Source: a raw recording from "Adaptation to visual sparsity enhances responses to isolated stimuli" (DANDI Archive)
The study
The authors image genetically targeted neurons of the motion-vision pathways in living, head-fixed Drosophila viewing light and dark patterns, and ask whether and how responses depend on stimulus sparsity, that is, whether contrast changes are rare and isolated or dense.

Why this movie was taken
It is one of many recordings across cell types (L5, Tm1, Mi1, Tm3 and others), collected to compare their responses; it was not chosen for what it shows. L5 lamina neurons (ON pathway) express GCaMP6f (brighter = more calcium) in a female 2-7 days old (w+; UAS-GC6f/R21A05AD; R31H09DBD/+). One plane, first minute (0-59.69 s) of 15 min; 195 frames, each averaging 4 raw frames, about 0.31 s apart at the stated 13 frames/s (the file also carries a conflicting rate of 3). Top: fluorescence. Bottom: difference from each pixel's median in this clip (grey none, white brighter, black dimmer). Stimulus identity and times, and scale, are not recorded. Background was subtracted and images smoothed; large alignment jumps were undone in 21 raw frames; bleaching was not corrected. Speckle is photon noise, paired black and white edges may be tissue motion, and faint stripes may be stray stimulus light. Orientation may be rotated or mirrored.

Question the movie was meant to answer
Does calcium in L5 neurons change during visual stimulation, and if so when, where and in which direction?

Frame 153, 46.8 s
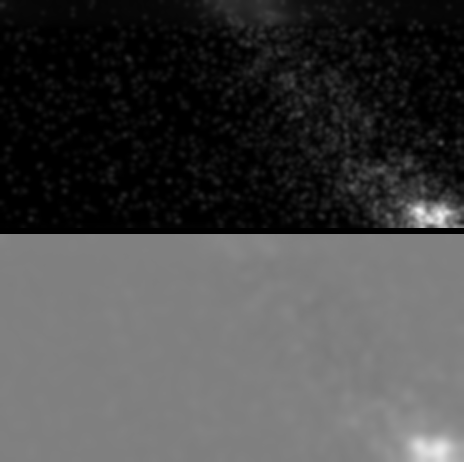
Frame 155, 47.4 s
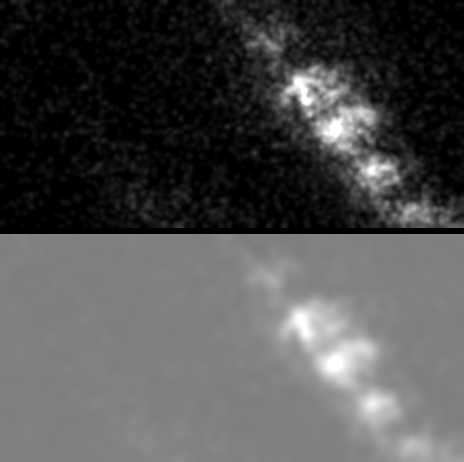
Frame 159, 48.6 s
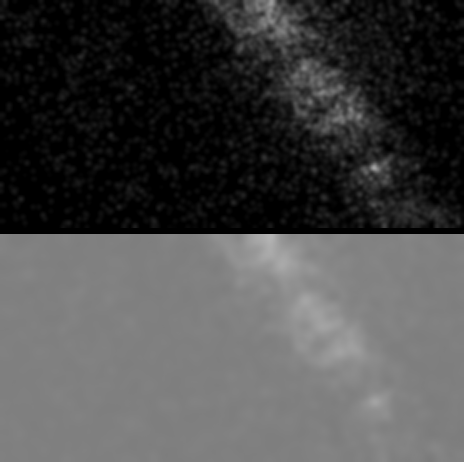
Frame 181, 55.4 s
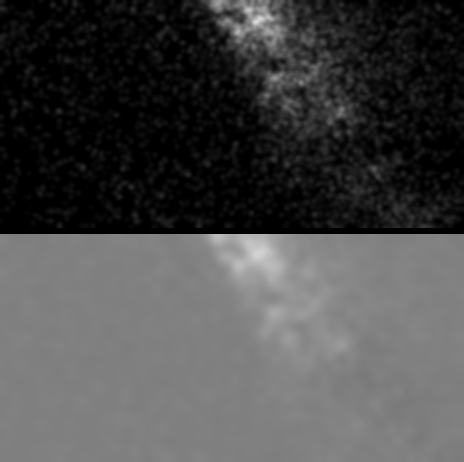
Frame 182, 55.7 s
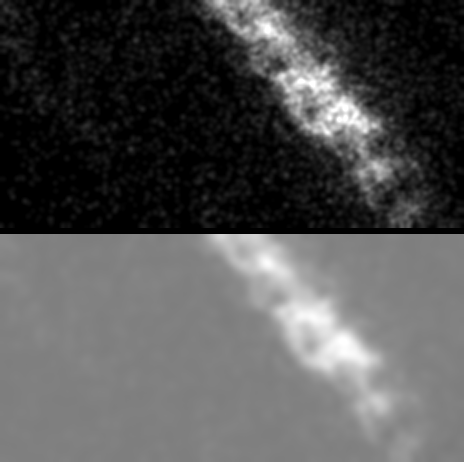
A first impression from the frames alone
End arbor leads one sweep and trails the opposite one by more than its position suggests. Frames: near 46.8 s this arbor is intensely bright while almost all of the row is dim. In the downward sweep it is still near rest at 56.3 s and peaks at about 56.9 s, when the arbors above are already fading. Its separation in time from its close neighbour looks large beside the roughly 0.4 to 0.5 s that the rest of the row takes. No such separate late arbor stands out in the 28.9 s sweep. Inference: it may sample a visual point farther away than its anatomical position implies, may belong to an adjacent column row entering the plane, or the later edges may differ in speed or orientation. Being early in one direction and late in the other argues against a fixed slow or fast cell.

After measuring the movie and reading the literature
Edge patch leads one sweep, trails its reverse
At the edge of the picture, one patch of fly visual neuron endings lit up early in one of two opposite sweeps and late in the other, most likely because it looks at a different point in space from the patch it partly overlaps, although movement of the tissue is not fully excluded.

Three tests this claim needs could not be run: repeats of each sweep, a depth stack, and a known stimulus speed and direction. The claim is therefore limited to one patch in one fly, in two single sweeps.

L5 neurons carry brightness signals into the medulla, one per column, and neighbouring columns view neighbouring points. A moving edge should light a row of arbors in order, and reverse the order on return. The first reader noticed that the lowest arbor was too early in one sweep and too late in the opposite one.

That timing is in the pixels. In the third sweep the end patch, B, rises at frame 152.4, before the rest; in the fourth it rises at 184.9, when the others had risen by 182.3. Against a line through the four upper arbors its centroid is 1.8 frames early and 2.1 late (0.31 s per frame). By half-rise the values are 0.8 and 2.9, so the claimed asymmetry depends on the measure.

The 'arbor' is two overlapping patches. A fits the row in both sweeps. In the first two sweeps B is weak and rises with A, although both sit about a frame off the line in the second. B rises within about a frame of A in 7 of 7 flashes, so it is not simply slow or fast.

The rest of the row supports a viewpoint explanation. After removing the trend along it, 11 of 12 blocks have opposite timing offsets in sweeps three and four (r -0.86), and Tm3 cells shown the same sequence give -0.63. The first pair of sweeps shows this only weakly. The simplest account is that the plane cuts more than one row of columns, and B looks elsewhere along the axis of the second pair. That cause is inferred.

Motion is the main rival. The row slides by about 25 displayed pixels, dim frames are displaced, and B lies at the cut edge. If B had gone out of focus in the fourth sweep, its resting light should have fallen; it did not (62-69 against 27-49 before), though spill from A weakens this test. Two facts remain awkward: B's offset is a step with no match among 228 row points or at the same size among 272 Tm3 points, and its sign opposes the cross-band trend. At the pace of the first sweeps it would span several columns.

Averaging four raw frames blurs timing but cannot make a multi-frame lag. Two other L5 movies contain no sweeps. The source paper was not found; its abstract does not mention this. Column-to-viewpoint maps are established (PMC12488493). The likeliest reading is ordinary retinotopy seen through a drifting plane.

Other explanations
1. Tissue or focus motion changes which tissue lies at the edge (about 22%). For: large drift; B is cut by the edge; its response is short (2.2-2.5 frames against about 4 in N and A); the resting end arbor registers between A and B. Against: B's resting light did not drop in mid-s4, though spill from A and weak light limit this test; B decays smoothly in both sweeps (s3 312, 296, 135, 74; s4 363, 186, 77); lateral registration leaves the lag. A depth stack is needed to exclude it.
2. A local break in the ordered map (about 5%, see novel case).
3. Averaging, alignment jumps or the excerpt alone (about 2%). Averaging 4 raw frames limits timing to about 0.3 s and frame 153 has a filled border, but B is bright in 153-155 and 185-188.
4. A slow or fast cell (about 1%): contradicted by the opposite signs and by 7 of 7 flashes.
Edges differing in axis between the pairs is part of the best explanation; directions are unrecorded.

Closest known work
Nearest opened: PMC12488493 (passages), a one-to-one map from medulla columns to viewing directions. Same principle, that a column's place sets where it looks; it is anatomical and has no L5 timing. What is left as new is one L5 edge patch, in one fly, with a step in timing.
PMC8371135 (opened passages): receptive fields of Tm9 and other terminals from calcium responses to bars in two orientations. Same kind of measurement; other cells.
PMC10103069 (opened passages): retinal muscles shift receptive fields, up to about 15 degrees. A common shift would move the whole row, not one patch.
PMC5582866: not opened, search result only.

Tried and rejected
Fixed boxes alone: contaminated by drift, so repeated after registration. Matrix factorisation: an end component strong in s3 and s4, but not a clean split from A. Blob position as proof of two cells: A and B differ by only 12-15 px after registration. Slow or fast cell: rejected by flashes. Full focal loss of B in mid-s4: no drop in resting light. Unusual timing elsewhere in the row: none beyond 1.0 frame, 0 of 228 points.

